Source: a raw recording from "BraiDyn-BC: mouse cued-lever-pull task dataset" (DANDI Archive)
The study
A collection of wide-field cortical calcium recordings from mice trained over 15 sessions to pull a lever after a tone for water; the same mice were also imaged at rest and, after training, under anaesthesia during sensory stimulation. It was made to relate cortex-wide activity to movement and to behavioural change during learning.

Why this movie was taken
It is one of the sensory-stimulation sessions. Female VG1-GC#53 (VGluT1-Cre::Ai162, 135 days), anaesthetised and head-fixed; GCaMP6s in excitatory neurons, imaged through intact skull, reports population activity, not single cells. Olfactory bulbs top, visual cortex bottom, left hemisphere left, though the picture may be rotated or mirrored. Left panel: blue-excited fluorescence. Right panel: blue minus violet dF/F against each pixel's 25th percentile in this clip, -5.4% (black) to +13.6% (white); some blood-flow signal may remain on vessels. Excerpt 0-59.4 s, 199 frames about 0.3 s apart, each averaging 9 raw frames; no length scale. Light flashes to left eye: 3.8-4.8, 31.7-32.7, 57.9-58.9 s. Right-side stimulus (logged as whisker, type uncertain): 19.7-20.7, 45.1-46.1 s. The excerpt was not chosen for its content. No behavioural video.

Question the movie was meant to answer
Does cortical activity change around each stimulus, where and when, and how does it compare with activity between stimuli?

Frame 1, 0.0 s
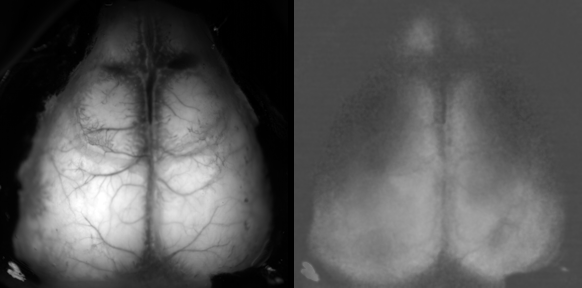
The dorsal cortex of this anaesthetised mouse is already active before any stimulus, and the activity is uneven. Excitatory neurons carry GCaMP6s, which brightens when spiking and synaptic input raise their calcium. Each patch therefore sums many cell bodies and processes, mostly in the upper layers, and the indicator's slow decay makes brief bursts outlast themselves.

Retinal signals reach visual cortex through the thalamus, and whisker signals reach barrel cortex through brainstem and thalamus. Both pathways mostly cross, so a left-eye flash should chiefly drive right visual cortex, and a right-side whisker stimulus left barrel cortex. The test is whether such responses stand out from the cortex's own activity.

At this moment, about 4 s before the first flash, calcium is raised across posterior cortex in both hemispheres and forward along the midline, while lateral frontal and anterior somatosensory territory sits near its low baseline. Within posterior cortex, a patch on each side, probably in or near primary visual cortex, is less active than its surroundings. One olfactory bulb is also brighter than the other. The rough bilateral symmetry suggests a spontaneous network event, in which callosal and thalamic connections recruit both hemispheres, as in slow waves under anaesthesia. A single frame cannot show whether it is rising, travelling or fading, and some residual blood-flow signal may contribute.

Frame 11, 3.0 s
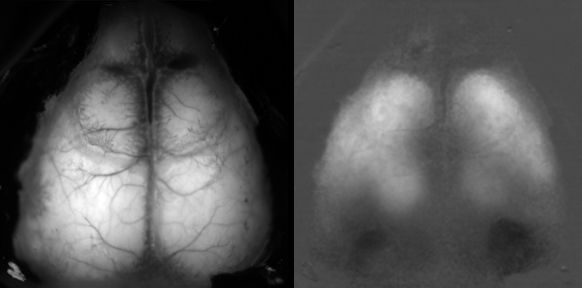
The cortex runs through two spontaneous waves of excitation before any stimulus, which settles what the first frame left open: the posterior and midline activity was travelling forward. By 0.6 s it occupies nearly the whole dorsal cortex. The posterior areas then quiet while anterolateral cortex stays active a little longer, and by 1.5 s most territory is near or below baseline.

One focus in left medial parietal or trunk somatosensory cortex is active in that lull, with a weaker partner on the right. Both hemispheres then re-engage by 2.1 s, so the second wave probably starts there. By 3.0 s calcium is highest in frontal and anterolateral cortex, while midline and visual areas have fallen.

Recurrence after about 1.5 s fits the slow oscillation known under anaesthesia, in which recurrent excitation recruits neurons and collective silence follows; these changes are too quick for blood flow alone. Presumed primary visual cortex is now especially quiet, so the coming flash meets a shifting baseline.

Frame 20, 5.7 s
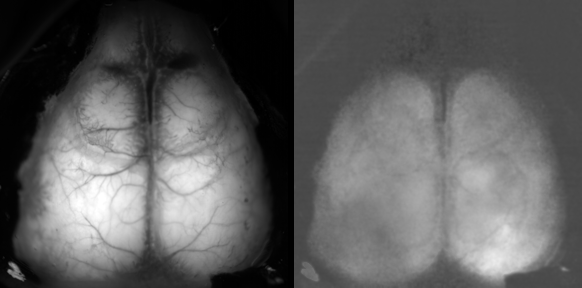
The first flash appears to drive right visual cortex early, as expected for a crossed pathway from the left eye, although the response rides on the slow oscillation. By 3.6 s, before the flash, the spontaneous wave has already refilled posterior and midline cortex, leaving both presumed primary visual patches quiet. By 4.2 s, about 0.4 s after flash onset, activity is falling across most of the cortex, left visual cortex included, yet right visual cortex has risen. At 4.5 s its medial, posterior part is a distinct focus and the right side is about 4% dF/F above the left, which sinks below baseline. A shared wave does not easily explain such opposite changes.

The right focus weakens by 4.8 s, still about 3% above the left. It rises far more strongly after the flash ends, peaking in this interval at 5.7 s around the patch's medial and posterior side. That lateralised activity outlasting the light argues against stray light. Thalamic input may have given a small early response and primed recurrent circuits that the next wave amplified; an off response or chance are alternatives.

The medial parietal or trunk focus also persists in the lull, now dominant on the right. Because similar foci preceded the flash, it is probably spontaneous.

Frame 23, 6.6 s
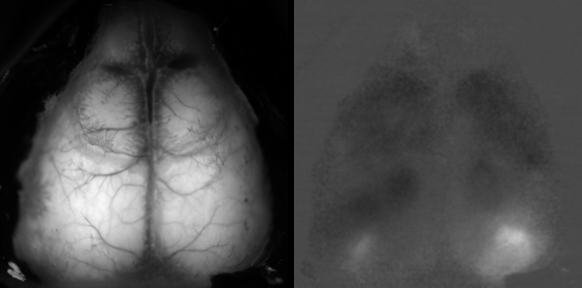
Visual cortex now stays active while the rest of the dorsal cortex falls silent, which strengthens the case that the flash engaged it. The broad wave collapses within about 0.9 s: lateral frontal and somatosensory territory quiets first, the midline holds on until about 6.3 s, and by 6.6 s frontal and parietal areas lie near or below baseline. The right parietal focus also fades. Since the same indicator decays this quickly elsewhere, slow calcium decay alone does not easily explain the persistence on the right, so those neurons are probably still firing.

The right response peaks near 6.0 s, then contracts from the posteromedial margin into the presumed primary visual patch. A smaller left focus emerges at 6.0 s in the formerly quiet patch and remains at 6.6 s. Callosal input, light reaching the other eye or uncrossed retinal input could contribute, but its appearance over a second after flash offset suggests delayed recurrent or wave-gated recruitment.

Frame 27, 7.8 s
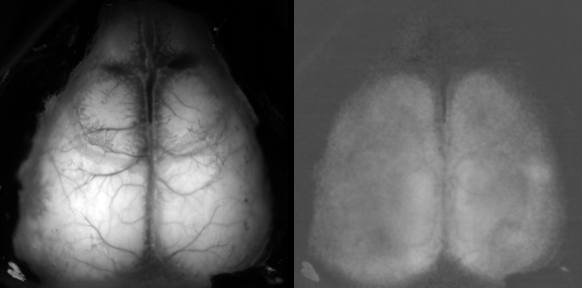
The cortex launches a new spontaneous wave, this time from the front, while the visual response dies away. Excitatory neurons in frontal and anterolateral cortex of both hemispheres begin to recruit at 6.9 s and strengthen by 7.2 s, when medial frontal and posterior cortex are still silent. Activity then fills nearly the whole dorsal cortex by 7.8 s, becoming strongest along posterior midline areas. The left posterolateral parietal or barrel territory is among the last to join. This front-to-back order reverses the first wave, so the slow oscillation has no fixed starting site; long-range corticocortical and thalamic connections probably spread it and keep the hemispheres together.

The left visual focus is essentially gone by 7.2 s and the right is much weaker, ending a response that outlasted the flash by about 2.4 s. Visual cortex does not lead this wave, and the left patch stays relatively quiet. Similar quiet before the flash argues against explaining this only by post-response fatigue. A right lateral focus, probably somatosensory or auditory, lights up without a logged stimulus.

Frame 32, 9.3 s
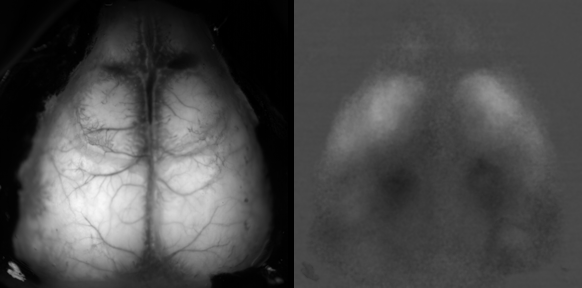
The slow wave finishes front to back, as it began, and frontal cortex starts the next one. Anterolateral neurons quiet from 8.1 s and fall to or below baseline by 8.4 s, while posterior and midline areas stay active until about 8.7 s. Frontal cortex then re-engages on both sides at 9.0 s, roughly 2 s after its previous onset, and is strongly active by 9.3 s over a silent posterior cortex. The pause probably reflects adaptation and lost recurrent drive, from which frontal networks recover first.

Visual cortex joins the wave on both sides at 8.1 s, over 3 s after the flash ended. On the right a compact focus in presumed primary visual cortex stands out until 9.0 s, but its lead over the matching left patch is only about 2% dF/F, against more than 6% at 6.3 s. The strongly lateralised response had therefore largely gone, and this flare is most simply the wave recruiting visual neurons; some lingering right-sided excitability remains possible. A weaker left posterolateral focus, perhaps barrel or lateral visual cortex, fades by 9.3 s.

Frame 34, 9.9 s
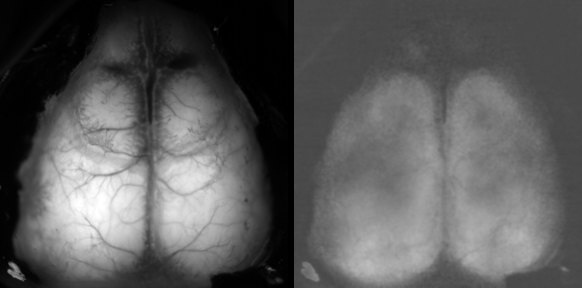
The frontal wave now recruits almost the whole dorsal cortex, but not as one continuous front. By 9.6 s, excitatory neurons along the midline and in posterior cortex have become active on both sides, while frontal activity persists and a parietal or somatosensory zone between them lags, most deeply on the left. By 9.9 s this zone has largely filled, posterior cortex is strongest and frontal cortex has begun to quiet. Excitation probably bypasses the zone through cingulate and retrosplenial cortex, or through long-range corticocortical or thalamic connections; a fast local front could be missed at 0.3 s sampling. The lagging neurons may be less excitable for now, or under stronger inhibition.

Both visual regions join this time, the right as a distinct focus at 9.6 s and the left without its earlier quiet patch. About 5 s after the flash, this is most simply wave recruitment. It shows that visual cortex is not consistently excluded from spontaneous waves, so late visual activity is weak evidence for a lasting flash response.

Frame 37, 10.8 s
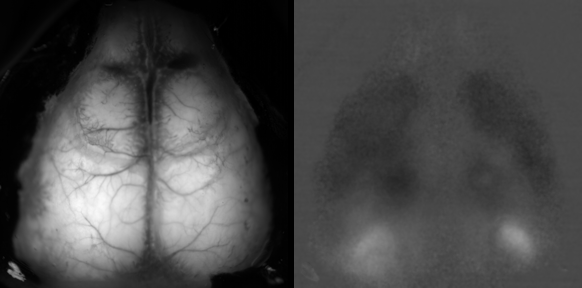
The slow wave ends over most of the cortex while both visual cortices keep firing, now without any light. Visual neurons on both sides brighten as compact foci by 10.2 s, within a wave that still covers posterior and midline cortex. By 10.5 s the lateral frontal and somatosensory areas have fallen near baseline while the midline holds on slightly longer, and by 10.8 s only the visual foci stand well above it. The left focus is broader and fading faster than the right. Left medial parietal cortex, which lagged in recruitment, is now among the quietest areas.

The two visual areas probably sustain this through local recurrent excitation or thalamic loops, kept in step by callosal or shared thalamic input. Because visual cortex outlasts a wave about 6 s after the flash, the 6.6 s note took similar persistence too readily as evidence of a flash response; the earlier right-sided dominance remains the better, though still inconclusive, clue.

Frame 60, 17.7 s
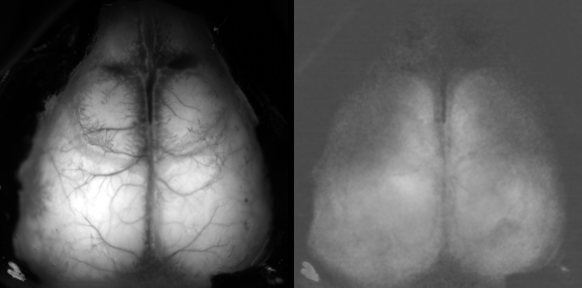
The cortex keeps alternating between widespread firing and near-silence with no stimulus, and visual, barrel and parietal neurons each take a distinct part. Nearly all of dorsal cortex is deeply quiet by 11.7 s. Left lateral somatosensory cortex, probably including barrel cortex, and frontal cortex recover first, at 12.0-12.3 s, and activity is widespread by 12.9-13.2 s. As that wave ends, both visual cortices persist as compact paired foci at 13.5-14.1 s, about 9 s after the flash, which again shows that slow visual shutdown needs no light. A frontal and anterolateral wave follows at 14.1-14.7 s, with a left lateral focus strong at 14.7-15.0 s, before any whisker stimulus, so activity there at 19.7 s will need cautious reading.

After another deep lull, only left medial parietal cortex, probably including trunk somatosensory neurons, stands out at 16.5 s, while its right counterpart is among the quietest areas. Posterior and midline cortex joins at 16.8 s and nearly the whole surface by 17.4 s, which supports the parietal origin proposed at 3.0 s. Local recurrent or thalamic drive probably ignites one side before long-range connections recruit the other. By 17.7 s anterolateral cortex is already quieting, while posterior and midline areas remain active, strongest at the left focus.

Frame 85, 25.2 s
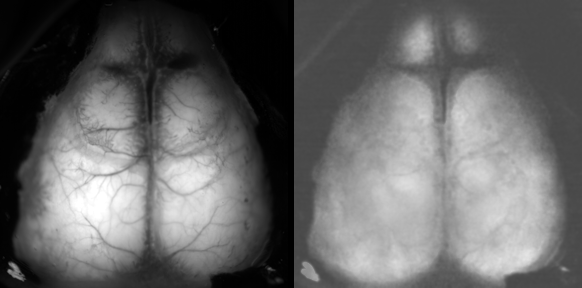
The right-side stimulus at 19.7 s arrives in an already active cortex and leaves no clear response. At 18.9 s posterior and midline neurons are active, and right posterolateral visual cortex is strong without light, up to 4% dF/F above the left at 19.2 s. A compact left medial parietal focus emerges at 19.2 s, before onset, with a weaker right partner at 19.5 s; it stands out most from its surroundings at 19.5-19.8 s and blurs into a broader rise by 20.4 s. It therefore began spontaneously, and its medial position suggests trunk or hindlimb cortex, not barrel cortex. Left lateral cortex, where a whisker response is expected, does brighten at 20.1-20.4 s, but its right counterpart rises almost as much and visual cortex rises more, so a spontaneous wave explains it equally well.

By 21.6 s both parietal areas are comparatively quiet. Frontal and anterolateral activity then climbs for over 2 s, to about 12% at 24.0-24.3 s, rejoined by visual cortex at 23.7-24.0 s, before activity fills most areas and both parietal foci return by 25.2 s.

The olfactory bulbs, left more strongly, begin brightening before the stimulus and stay active through the cortical lull. Their neurons probably follow separate, perhaps breathing- or odour-related drive, though slow blood-flow residue could contribute.

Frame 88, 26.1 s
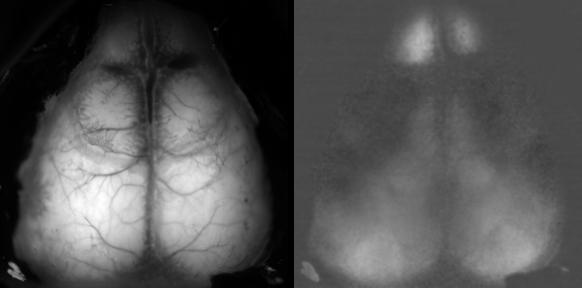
The spontaneous wave is switching off from front to back, and visual cortex on both sides is again the last to fall silent, with no recent light to explain it. At 25.5 s left lateral somatosensory neurons are already quieting, ahead of their right counterparts, while visual cortex and the paired parietal foci still strengthen. By 25.8 s frontal and anterolateral activity is falling on both sides. By 26.1 s those areas are near or below baseline, the midline is weak, and broad visual foci remain, though they too are fading.

This ending, about 21 s after the flash, resembles the one at 10.8 s. Slow visual shutdown is therefore probably a property of the network, perhaps from stronger recurrent or thalamic support, and not a flash signature. The parietal pair, now stronger on the right, fades with the wave, so these foci do not only seed waves; their unprompted return further weakens the stimulus reading at 20.1 s.

The olfactory bulbs stay strongly active throughout, supporting a drive separate from the cortical rhythm.

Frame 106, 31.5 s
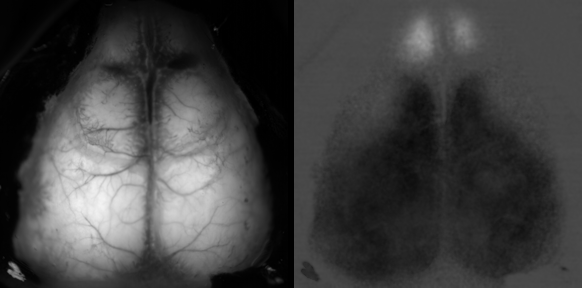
The cortex passes through two more spontaneous waves, then falls nearly silent just before the second flash. Visual cortex completes its shutdown first, falling on both sides from about 6% dF/F at 26.1 s to near baseline at 26.7 s, when frontal and somatosensory cortex is deeply quiet. It then leads the next wave: visual and neighbouring posterior neurons re-ignite at 27.0 s and are strongly active at 27.3 s, before activity becomes widespread by 27.6-27.9 s and is mostly gone by 28.8 s. So the area that stops last can also start first, within about 0.3 s of its own pause.

Right medial parietal cortex, probably including trunk somatosensory neurons, stays above its surroundings in that lull. It strengthens at 29.4 s with a weaker left partner, posterior and midline areas recruit at 29.7 s around two quiet visual patches, and frontal and anterolateral cortex follows by 30.3-30.6 s. This mirrors the left-sided start near 16.5 s, so either hemisphere can probably seed a wave.

At 31.5 s both visual cortices are low, giving the flash a more even baseline than before. A spontaneous wave is probably also due soon, so bilateral recovery alone would not show a response.

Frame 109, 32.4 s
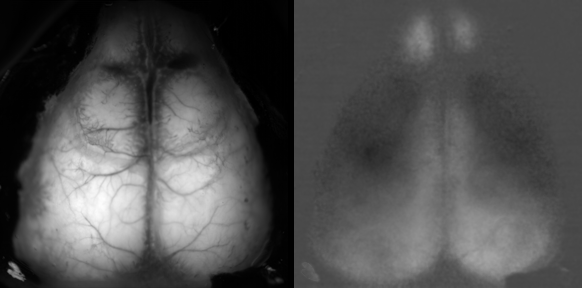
The second flash coincides with a rapid ignition of posterior cortex, another candidate light response with the same side and similar latency as the first. At 31.8 s, about 0.1 s after onset, most of the cortex sinks further into silence, but medial posterior neurons begin to rise faintly on both sides, with a more defined focus on the right. By 32.1 s, 0.4 s after onset, visual cortex is active on both sides and nearly 2% dF/F stronger on the right; by 32.4 s activity has run forward along the midline, while anterolateral cortex lags, with left somatosensory neurons the quietest.

This right bias fits the crossed pathway, and the right visual patch joins early, unlike at 29.7 s when both patches lagged a spontaneous wave. Thalamic input probably reached a network ready to fire and triggered a wave, with callosal or shared thalamic drive recruiting the left. The staggered spread argues against stray light. However, the bias is smaller than the roughly 4% at 4.5 s, when the left fell as the right rose. A wave was also due, the earliest rise is bilateral and faint, and visual cortex has led without light before, so coincidence remains possible.

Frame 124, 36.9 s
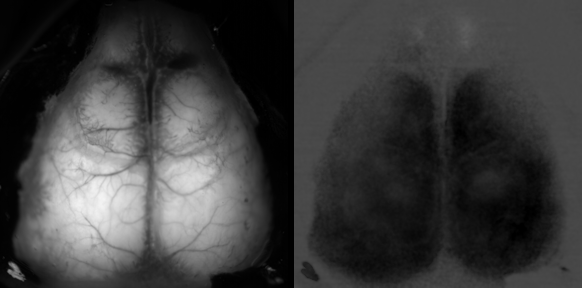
The visual cortices fire strongly after the second flash, but the side bias switches twice. The early right lead is lost by 32.7 s, and left visual cortex is strongest at 33.0 s, over 2% dF/F above the right, within a now cortex-wide wave. The right overtakes from 33.6 s, when it peaks at about 7%. By 33.9 s most midline and parietal neurons have fallen silent, while visual cortex on both sides and anterolateral cortex stay active, the right visual focus being larger and stronger. Right visual cortex thus peaks about 1.9 s after this onset and 2.2 s after the first, which favours a delayed phase of recurrent activity after thalamic input. Yet the spell of left dominance does not fit a simple crossed response, and unprompted bilateral foci at 10.8 s keep coincidence open.

Another wave fills the cortex by 34.8-35.4 s, with right lateral somatosensory territory lagging. This time it ends back to front: visual cortex is low by 36.0 s while anterolateral cortex persists, so visual cortex is not always last to quiet. Paired medial parietal foci then outlast their surroundings, left stronger at 36.3 s and right slightly clearer by 36.9 s, when nearly all cortex is profoundly silent. The olfactory bulbs fade steadily across these waves, reaching baseline by about 36 s.

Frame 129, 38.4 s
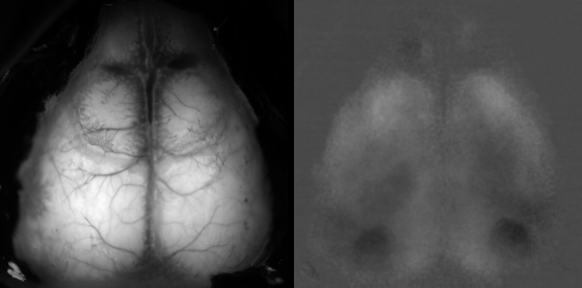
The cortex drops into a still deeper silence and then restarts from the front and sides, with the left hemisphere slightly ahead. By 37.5 s the faint parietal foci have been lost too, so this time they did not seed the next wave. Left anterolateral and somatosensory neurons begin to recover at 37.8 s, while most of the right hemisphere stays silent. By 38.1 s frontal and anterolateral cortex is active on both sides, and by 38.4 s moderate activity covers most of the cortex, including the posterior midline.

Medial parietal neurons, the last to be active in the lull, are now among the late joiners, especially on the left; they may still be recovering from that firing. Both presumed primary visual patches stay quiet, the right more deeply. Over 5 s after the second flash, no sustained light response remains, but similar quiet at 3.6 s and 29.7 s means this need not be fatigue from the flash. The probable seeds are local networks escaping shared adaptation first, with long-range connections then recruiting the rest.

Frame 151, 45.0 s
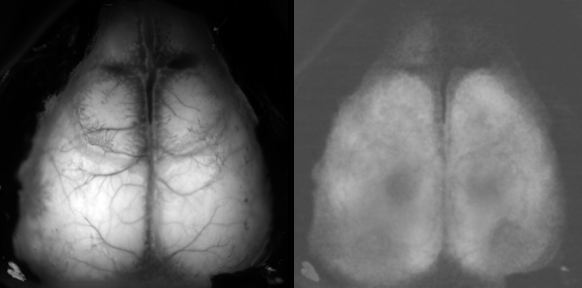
The cortex completes further spontaneous waves and enters the second right-side stimulus in a highly active state, a poor baseline for detecting a response. At 39.6 s both presumed primary visual patches fire as compact foci while anterolateral cortex is quiet. About 7 s after the flash, this again looks like delayed, network-driven recruitment of visual neurons. By 40.5 s nearly all cortex is deeply silent; activity is broad by 41.4 s, then mainly posterior and midline at 42.9 s and anterolateral at 43.8 s.

By 45.0 s, just before the stimulus, firing is strong almost everywhere. Left lateral somatosensory cortex is already about 2% dF/F above its right counterpart, so a barrel response could be masked. Medial parietal neurons on both sides have stayed below their immediate surroundings since 40.5 s and fall deepest between waves. They still join each wave, however, reaching the cortical average at 41.4 and 43.2 s, so they are weakened, not excluded. This follows only faint activity at 39.6 s, which makes the recovery-from-firing explanation at 38.4 s less convincing; locally stronger inhibition or weaker thalamic drive is possible. A further rise confined to left lateral cortex would be the most informative sign of a whisker response, although late wave recruitment could mimic it.

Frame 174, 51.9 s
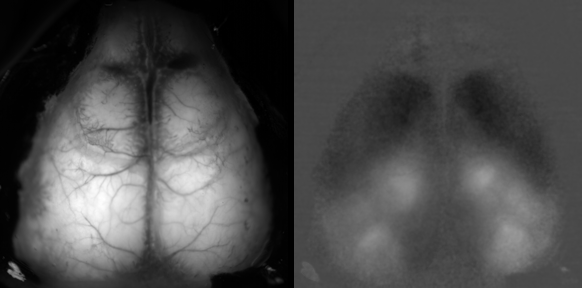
The second right-side stimulus may engage left barrel cortex, although the wave under way confuses the reading. Left lateral somatosensory neurons, probably including barrel cortex, climb to about 11% dF/F at 45.6 s, their highest level so far, and their lead over the right doubles from about 2% before onset to over 4% at 45.6-45.9 s. Side and place fit a crossed whisker pathway. Against this, the left was already rising before onset, and left visual cortex brightens by a similar margin without light, so a left-biased wave could explain both. Left medial parietal cortex, by contrast, is among the quietest areas at 46.2 s.

The slow rhythm continues. A posterior and midline wave peaks at 47.1 s and is fading at 47.4 s; frontal and anterolateral cortex starts the next at 48.0 s, activity is widespread by 48.6 s, and posterior cortex dominates at 49.2-49.5 s. Parietal neurons strengthen by 48.6 s, the right becoming a strong focus at 49.5 s. At 50.7 s right posterolateral cortex is strongest, over 4 s after the stimulus and on its own side, so spontaneous recruitment is likelier. By 51.9 s frontal cortex is deeply silent while paired parietal and visual foci persist. The parietal switch from relative weakness to persistence suggests that local excitability drifts over several waves, perhaps through changing inhibition or thalamic drive.

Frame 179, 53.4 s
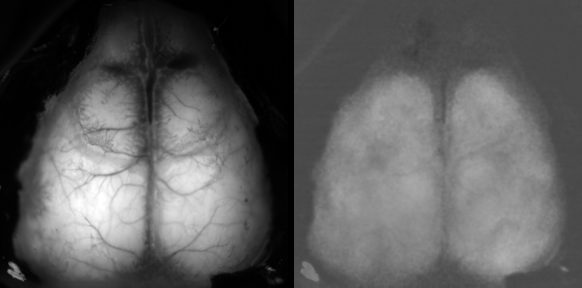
The cortex starts another spontaneous wave from the front and sides, and within about a second it involves nearly the whole dorsal surface. The paired parietal and visual foci fade by 52.2 s, when frontal cortex is at its quietest. By 52.5 s anterolateral neurons on both sides have begun to fire, slightly more on the left, while midline and posterior medial cortex stay silent. Activity is broad by 52.8 s and strong almost everywhere by 53.4 s.

The right parietal focus never fully quiets, but it weakens as anterolateral cortex rises, so it probably did not seed this wave. The most silent region firing first suggests that frontal networks had recovered from adaptation. Midline cortex lags here, unlike at 9.6 s, so the midline is not a fixed route. A small left somatosensory zone also lags.

The olfactory bulbs stay low, again separate from the cortical rhythm. With no stimulus for over 6 s, near-maximal recruitment needs no sensory trigger.

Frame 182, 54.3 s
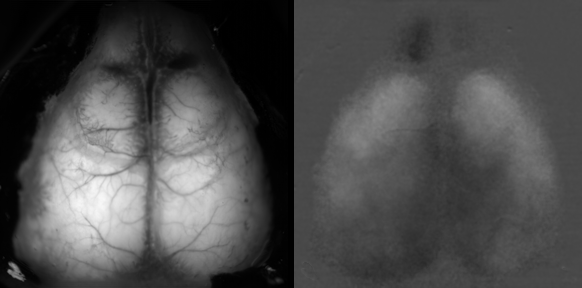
The spontaneous wave shuts down from the posterior midline outward and forward, so the cortex that fired first is also the last to stop. Midline and medial posterior neurons are already quieting at 53.7 s, while frontal and anterolateral neurons are still strengthening. By 54.0 s the silence reaches parietal cortex, earlier on the right, and by 54.3 s only paired frontal and anterolateral bands stay clearly active, themselves fading.

Midline cortex joined late and left early, so time since recruitment alone does not set when a region stops. Frontal networks probably have stronger recurrent or thalamic support in this cycle, while inhibition or weaker input may cut posterior firing short. The ending at 36.0 s was similar, though earlier waves ended the opposite way.

The right parietal focus that survived the previous lull is now among the quietest areas, perhaps after prolonged firing. Right visual cortex briefly outlasts its medial neighbours, over 21 s after the last flash, again without needing light.

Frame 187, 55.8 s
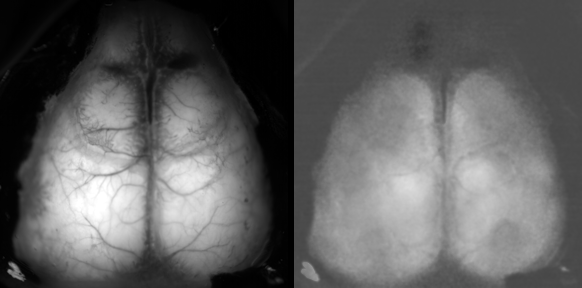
Paired medial parietal foci, probably including trunk somatosensory neurons, now start a wave, the clearest case of parietal seeding in this movie. As the last frontal and anterolateral activity dies away at 54.6 s, both foci emerge, left slightly ahead. By 54.9 s they are compact and strong while nearly all other cortex is silent. By 55.2 s activity reaches frontal and posterior cortex together, so recruitment probably uses long-range corticocortical or thalamic connections, though a fast front could fit between samples.

Both presumed primary visual patches stay out at first. The right one has a sharp border, suggesting that excitability or thalamic drive differs between cortical areas. Both have largely filled by 55.8 s, when midline and parietal cortex are strongest and lateral frontal cortex is already easing.

The right parietal focus's rapid return weakens the fatigue explanation at 54.3 s. With no stimulus for over 8 s before the foci appear, this synchronous ignition is spontaneous, so similar parietal foci during stimuli are poor evidence of a response.

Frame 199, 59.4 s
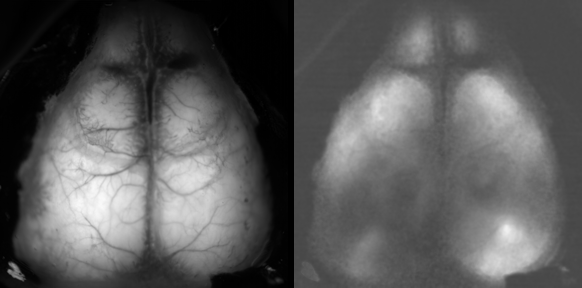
The third flash meets a visual cortex that has already ignited by itself, but the right side then gains activity while the left loses it. Posterior cortex quiets at 56.7 s, leaving both visual patches low, although frontal cortex stays strongly active. By 57.3-57.6 s, before onset, visual neurons on both sides are already strongly and almost equally active, so light cannot have started this event. Both form compact foci at 58.2 s. The right climbs to about 12% dF/F at 58.5 s, 0.6 s after onset, as the left declines; the left is faint by 59.4 s, whereas the right re-strengthens after the flash ends, nearly 6% above it.

Crossed thalamic input probably boosted and prolonged recurrent firing on the right. Right dominance has now followed all three flashes, though with different delays and a spell of left dominance after the second. Unprompted right-sided visual activity of up to about 4%, at 18.9-19.5 s, keeps this inconclusive.

Frontal and anterolateral cortex also stays active while parietal cortex quiets, a separate part of the spontaneous rhythm. The olfactory bulbs re-engage, left more strongly by the end, probably again on their own drive. Overall, flashes probably bias visual cortex within ongoing activity that they do not control.

